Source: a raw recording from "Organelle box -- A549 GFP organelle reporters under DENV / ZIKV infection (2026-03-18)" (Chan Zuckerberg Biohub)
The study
The archive filmed live A549 human lung adenocarcinoma cells, each well carrying one of six GFP-tagged organelle markers, under Dengue infection, Zika infection or no infection (two control wells), to record organelles and cell shape over time. For this marker there are 9 Dengue, 9 Zika and 18 control fields.

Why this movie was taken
It is an uninfected control, for comparison with infected wells at the same fixed contrast. Left panel: GFP-tagged RAB11A, a marker for recycling endosomes, as a maximum projection that may not span the cells' whole depth, shown with gamma 0.7; the brightest parts can saturate. Right panel: label-free phase of the same field, one plane, reconstructed from brightfield. Spinning-disk confocal; 0.353 µm per pixel. Only 4 frames, at 0, 6, 12 and 18 h after the first; filming began a few hours after virus was added to the infected wells. Cells can move, divide or detach unseen between frames. No nuclear or infection channel is shown. Bleaching, drift and focus are not corrected. Fields of one well may overlap and are not independent replicates.

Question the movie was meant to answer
Without virus, how do the RAB11A signal and the cells' number, shape and arrangement compare across the four time points, if they differ at all?

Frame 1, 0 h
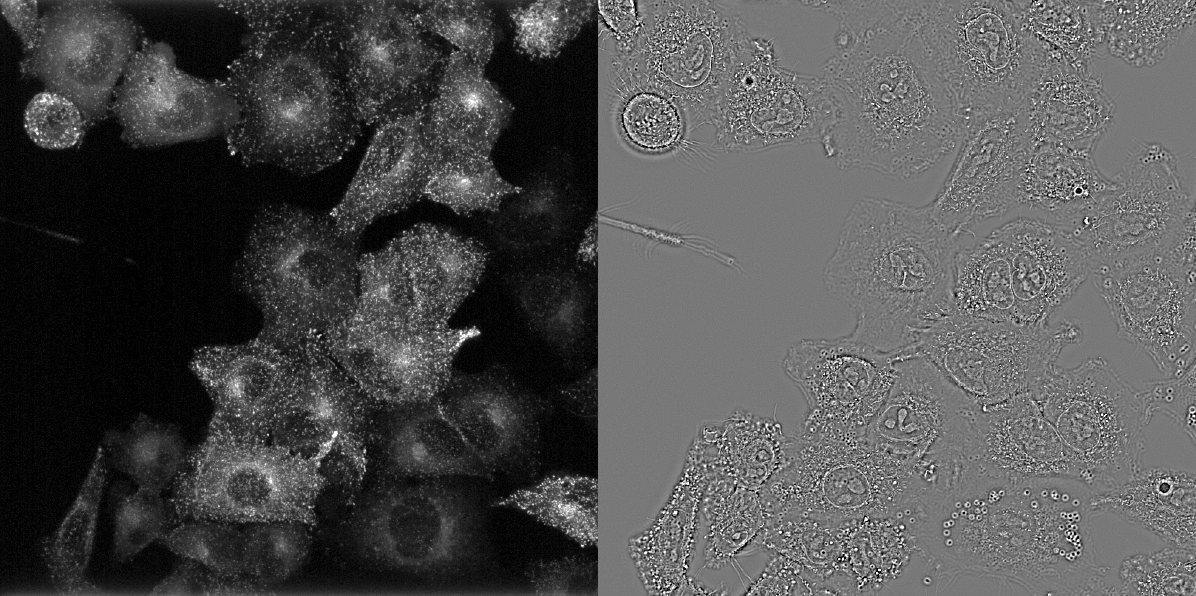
These A549 cells are lung adenocarcinoma cells growing as a flat, partly joined epithelial sheet. RAB11A is a small GTPase that, as known from other work, switches between GTP- and GDP-bound states on recycling endosomes. It recruits motors and tethers that return internalised receptors and adhesion proteins to the plasma membrane, often by way of a hub near the centrosome. Flaviviruses enter by endocytosis and remodel internal membranes, so this uninfected field shows what recycling endosomes and cell shape do over 18 h without virus.

At the start, the recycling system looks well organised. Many cells hold a bright RAB11A focus beside a dark nucleus, probably the pericentrosomal compartment, with fine puncta scattered out to the cell edge. Some margins and contacts are especially rich in RAB11A, which could mean local delivery or simply thicker, overlapping membrane. Signal differs greatly between neighbours, probably reflecting unequal tagged-protein levels, though cell height may contribute.

Most cells are well spread, with clear nuclei and nucleoli, and border a large cell-free area they could move into. One rounded cell, trailing fine fibres and packed with puncta, is probably in mitosis, although detachment could look similar. A broad cell low in the field carries large round vesicles or droplets of unknown identity.

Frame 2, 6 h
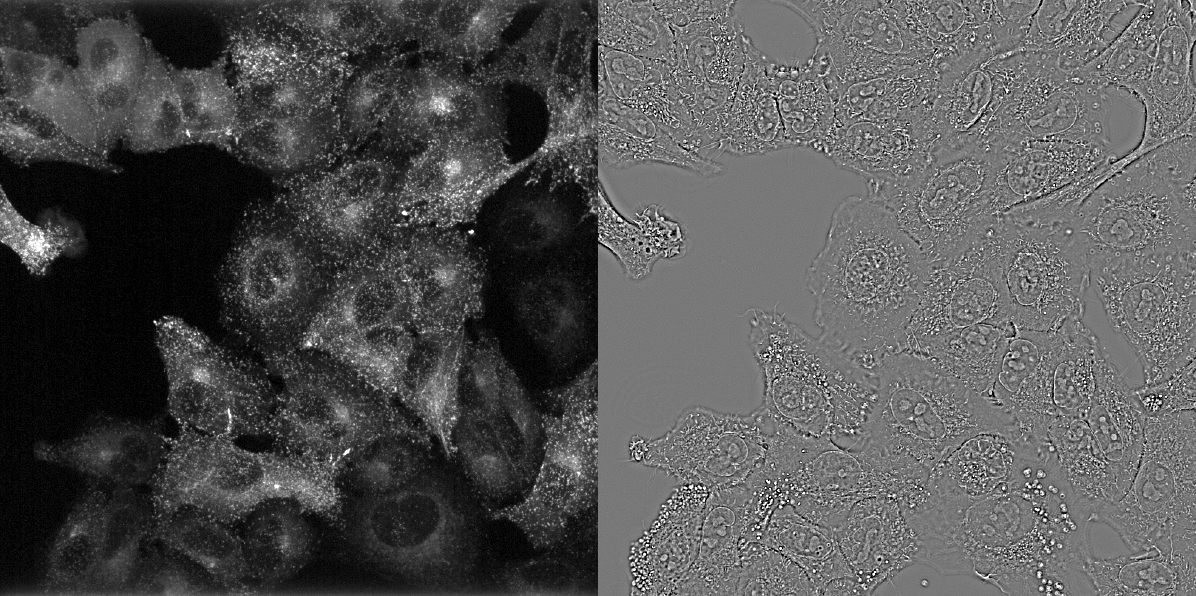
The uninfected sheet has become more crowded and is partly filling its open space, while the recycling system stays broadly the same: perinuclear RAB11A foci plus peripheral puncta. Visible nuclei rise from about 30 to about 40 and cell cover from about 72% to 84% of the field, probably through migration and division together. The rounded cell is gone and flat cells occupy its place. This fits completed mitosis, but some of them carry a hazier label than its coarse puncta and may be neighbours that moved in.

At the free edge, one cell extends a pointed protrusion dense with RAB11A puncta. Another has entered the gap where only a thin process lay before. Its front is folded and ruffled, with large clear vacuoles, and is poor in RAB11A, while the puncta pack just behind. Such ruffles may be engulfing fluid by macropinocytosis, with recycling endosomes returning membrane to the edge, though thickness also affects brightness.

In a broad cell facing the gap, probably one seen earlier with RAB11A on one side of its nucleus, RAB11A now rings the nucleus, which has become rounder and granular with no clear nucleoli. It may be preparing to divide, so layout can change with the cell cycle, without virus.

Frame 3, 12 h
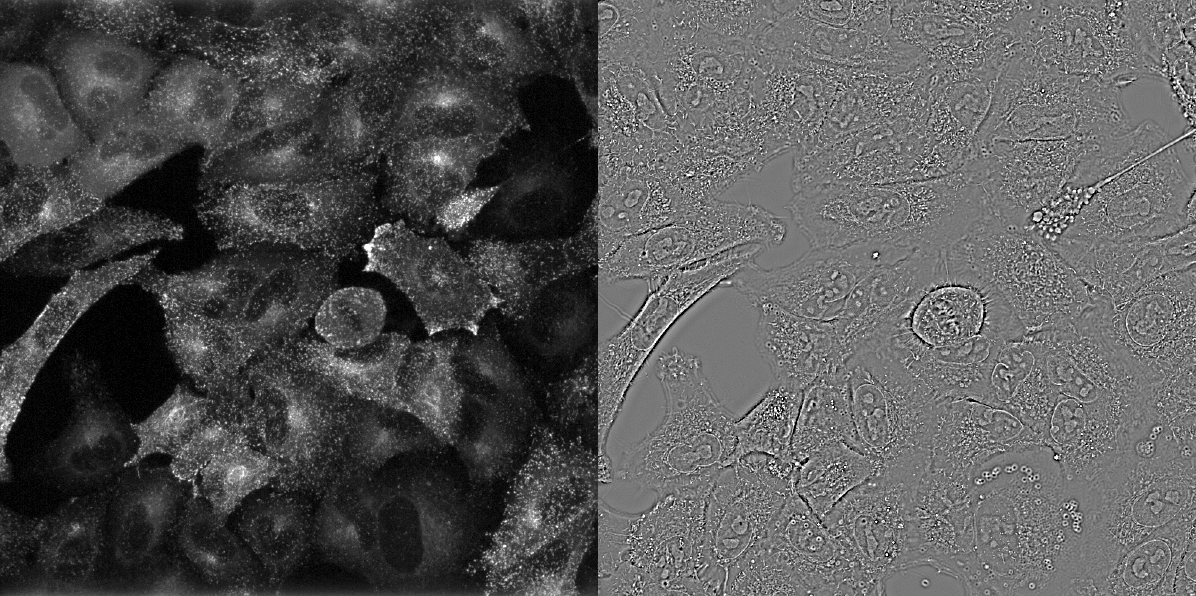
The uninfected sheet has nearly closed its open space: cells cover about 95% of the field, with roughly 45 nuclei. Long, stretched cells, at least one rich in RAB11A puncta, reach across from the far side and meet or nearly meet the opposite cells, so migration brought in much of this cover. The dim pointed cell at the lower edge now extends upward rather than sideways, suggesting that protrusions are re-aimed within hours.

Near where RAB11A ringed a granular nucleus, two flat nuclei now lie side by side, each near its own RAB11A focus, as division and re-formation of the hub would leave them; the link is a guess. A newly rounded cell with fine surrounding fibres has puncta throughout except a dark central band, probably the chromosomes of a mitotic cell. It shows no clear focus, although in other cells recycling endosomes stay linked to the spindle poles in mitosis [PMC12852427]. Its neighbour concentrates RAB11A at spiky margins, perhaps through edge-directed recycling or membrane retraction and folding.

Elsewhere, a broad process has become a thin tether ending in a vesicle-packed, RAB11A-rich clump, probably a retracting tail or cell fragment. Most flat cells keep perinuclear clusters and scattered puncta, so crowding has not visibly dismantled this organisation.

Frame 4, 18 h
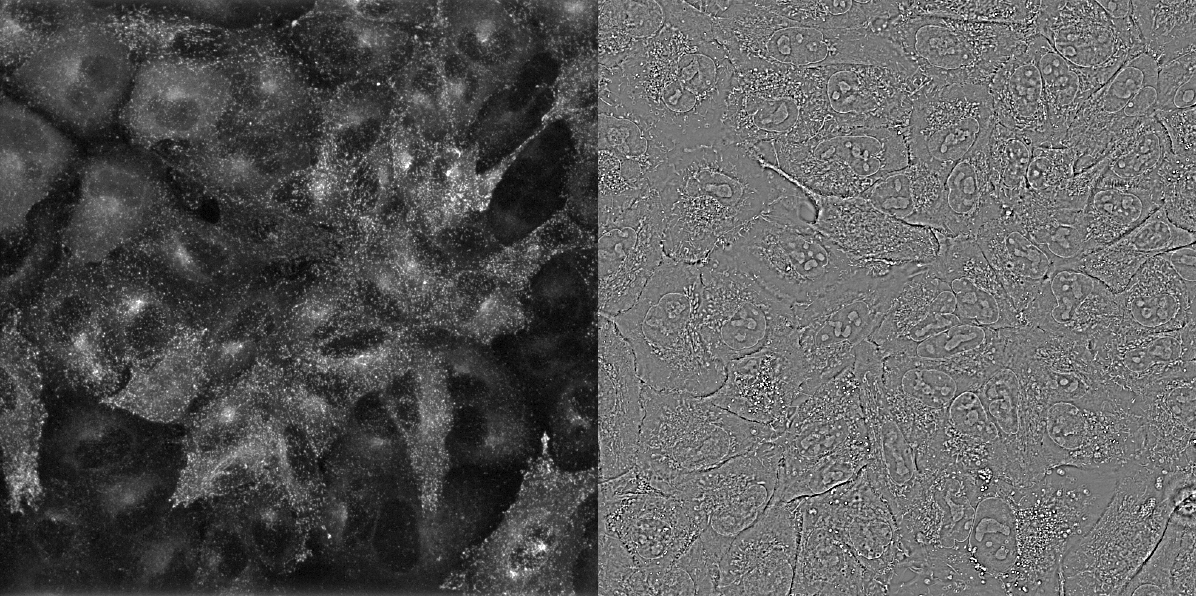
The uninfected cells have closed the sheet: the large opening is now occupied by flat, nucleated cells, with at most tiny slits left. About 55 nuclei are visible, so closure came with more cells, by division and entry from outside, rather than each cell spreading wider; area per nucleus has fallen from about 1,000 to about 800 µm² since the start. Several newcomers hold a compact RAB11A focus beside the nucleus plus scattered puncta, so the recycling hub is kept, or re-formed, once cells settle.

The dim cell at the former edge has lost its distinct upward protrusion and is hemmed in by brighter neighbours, as expected if contact restrains protrusion. Flat cells with closely packed nuclei lie where the rounded cell was, fitting completed mitosis without proving it: one broad cell elsewhere has kept two unequal nuclei around one shared RAB11A focus since 6 h, so paired nuclei alone are not a fresh division. Where the tethered clump was, a broad RAB11A-rich body tapers back along a similar line, so a retracted process may have spread again.

RAB11A-rich cells with tapered, ragged ends now seem to overlap dim neighbours, so motility probably continues as rearrangement. Over 18 h, then, crowding and shape changed greatly while RAB11A organisation stayed broadly similar, with marked cell-to-cell variation that infected wells must be judged against.

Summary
RAB11A marks endosomes that return internalised receptors and adhesion proteins to the cell surface, often through a hub near the centrosome. These uninfected A549 cells kept that broad layout, a perinuclear focus plus scattered puncta in many cells, while their sheet was rebuilt around it. At 0 h the sheet bordered a large open space. By 6 h cells had advanced along its upper side, one with a ruffled, vacuolated front, and RAB11A puncta filled a pointed protrusion. By 12 h elongated cells reached across and only smaller gaps remained. By 18 h flat, nucleated cells had closed the sheet almost completely. Migration carried cells in, but visible nuclei also rose about 1.8-fold, close to what division alone would give with an A549 cycle of about 21 h [PMC4964947]. Rounded cells at 0 and 12 h, the later one with a dark central band that may be its chromosomes, also suggest division, though none was seen. Recycling could supply membrane and adhesion proteins to moving edges; a RAB11 effector supports A549 motility [PMC5739595]. This movie shows only where RAB11A lies, not what it delivers.

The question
Mostly yes for number, shape and arrangement. By-eye counts give about 30, 40, 45 and 55 visible nuclei, and cells cover about 72, 84, 95 and nearly 100% of the field; some entered from outside. Area per nucleus fell by about a fifth. Shape shifted from spread cells at an open margin (0 h), through pointed and elongated cells (6 and 12 h), to a near-continuous sheet with some overlap (18 h). Gaps also shrank in three other uninfected fields. RAB11A kept its foci and puncta in all four frames, with large differences between cells. Its mean over the whole field rose by more than half, mostly because more of the field held cells. Per cell-covered area it ended about 17% higher, with overlap a possible cause, while the other three control fields ended 2–8% lower. So the controls show no consistent trend, and modest changes cannot be told from cell replacement, thickness, focus and bleaching. These four fields, some sharing a well, cannot represent all controls or show what virus does.

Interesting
1. One broad cell, probably the same throughout, carries round vesicles about 2 µm across that lie on both sides of the nucleus at 0 h and on one side at 6 h; by 18 h that region holds mostly smaller ones. RAB11A does not clearly outline them, so they may be lipid droplets, macropinosomes or lamellar-body-like organelles. Confidence in their identity is low. Neutral-lipid dye, dextran uptake and lysosomal dye would separate these.

2. RAB11A rings the nucleus in a cell facing the gap at 6 h, where one side dominated at 0 h. Its nucleus has turned granular without clear nucleoli, and at 12 h two adjacent nuclei with separate foci lie nearby, so it may have been entering mitosis. The droplet-rich cell also has a looser ring at 0 and 6 h, so a ring alone is not a sign of division. The ring is clear; confidence in its cause is low to moderate. Imaging every few minutes with centrosome, microtubule and DNA markers would test this.

3. A cell at 12 h has RAB11A-rich, spiky margins, although the dark areas around it are largely cell-covered in phase. It may be retracting or crawling over dim neighbours, with recycling biased to its edge; membrane folding is an alternative. Confidence is moderate for overlap, low for delivery. Z-stacks with a membrane marker and transferrin or integrin recycling assays would help.

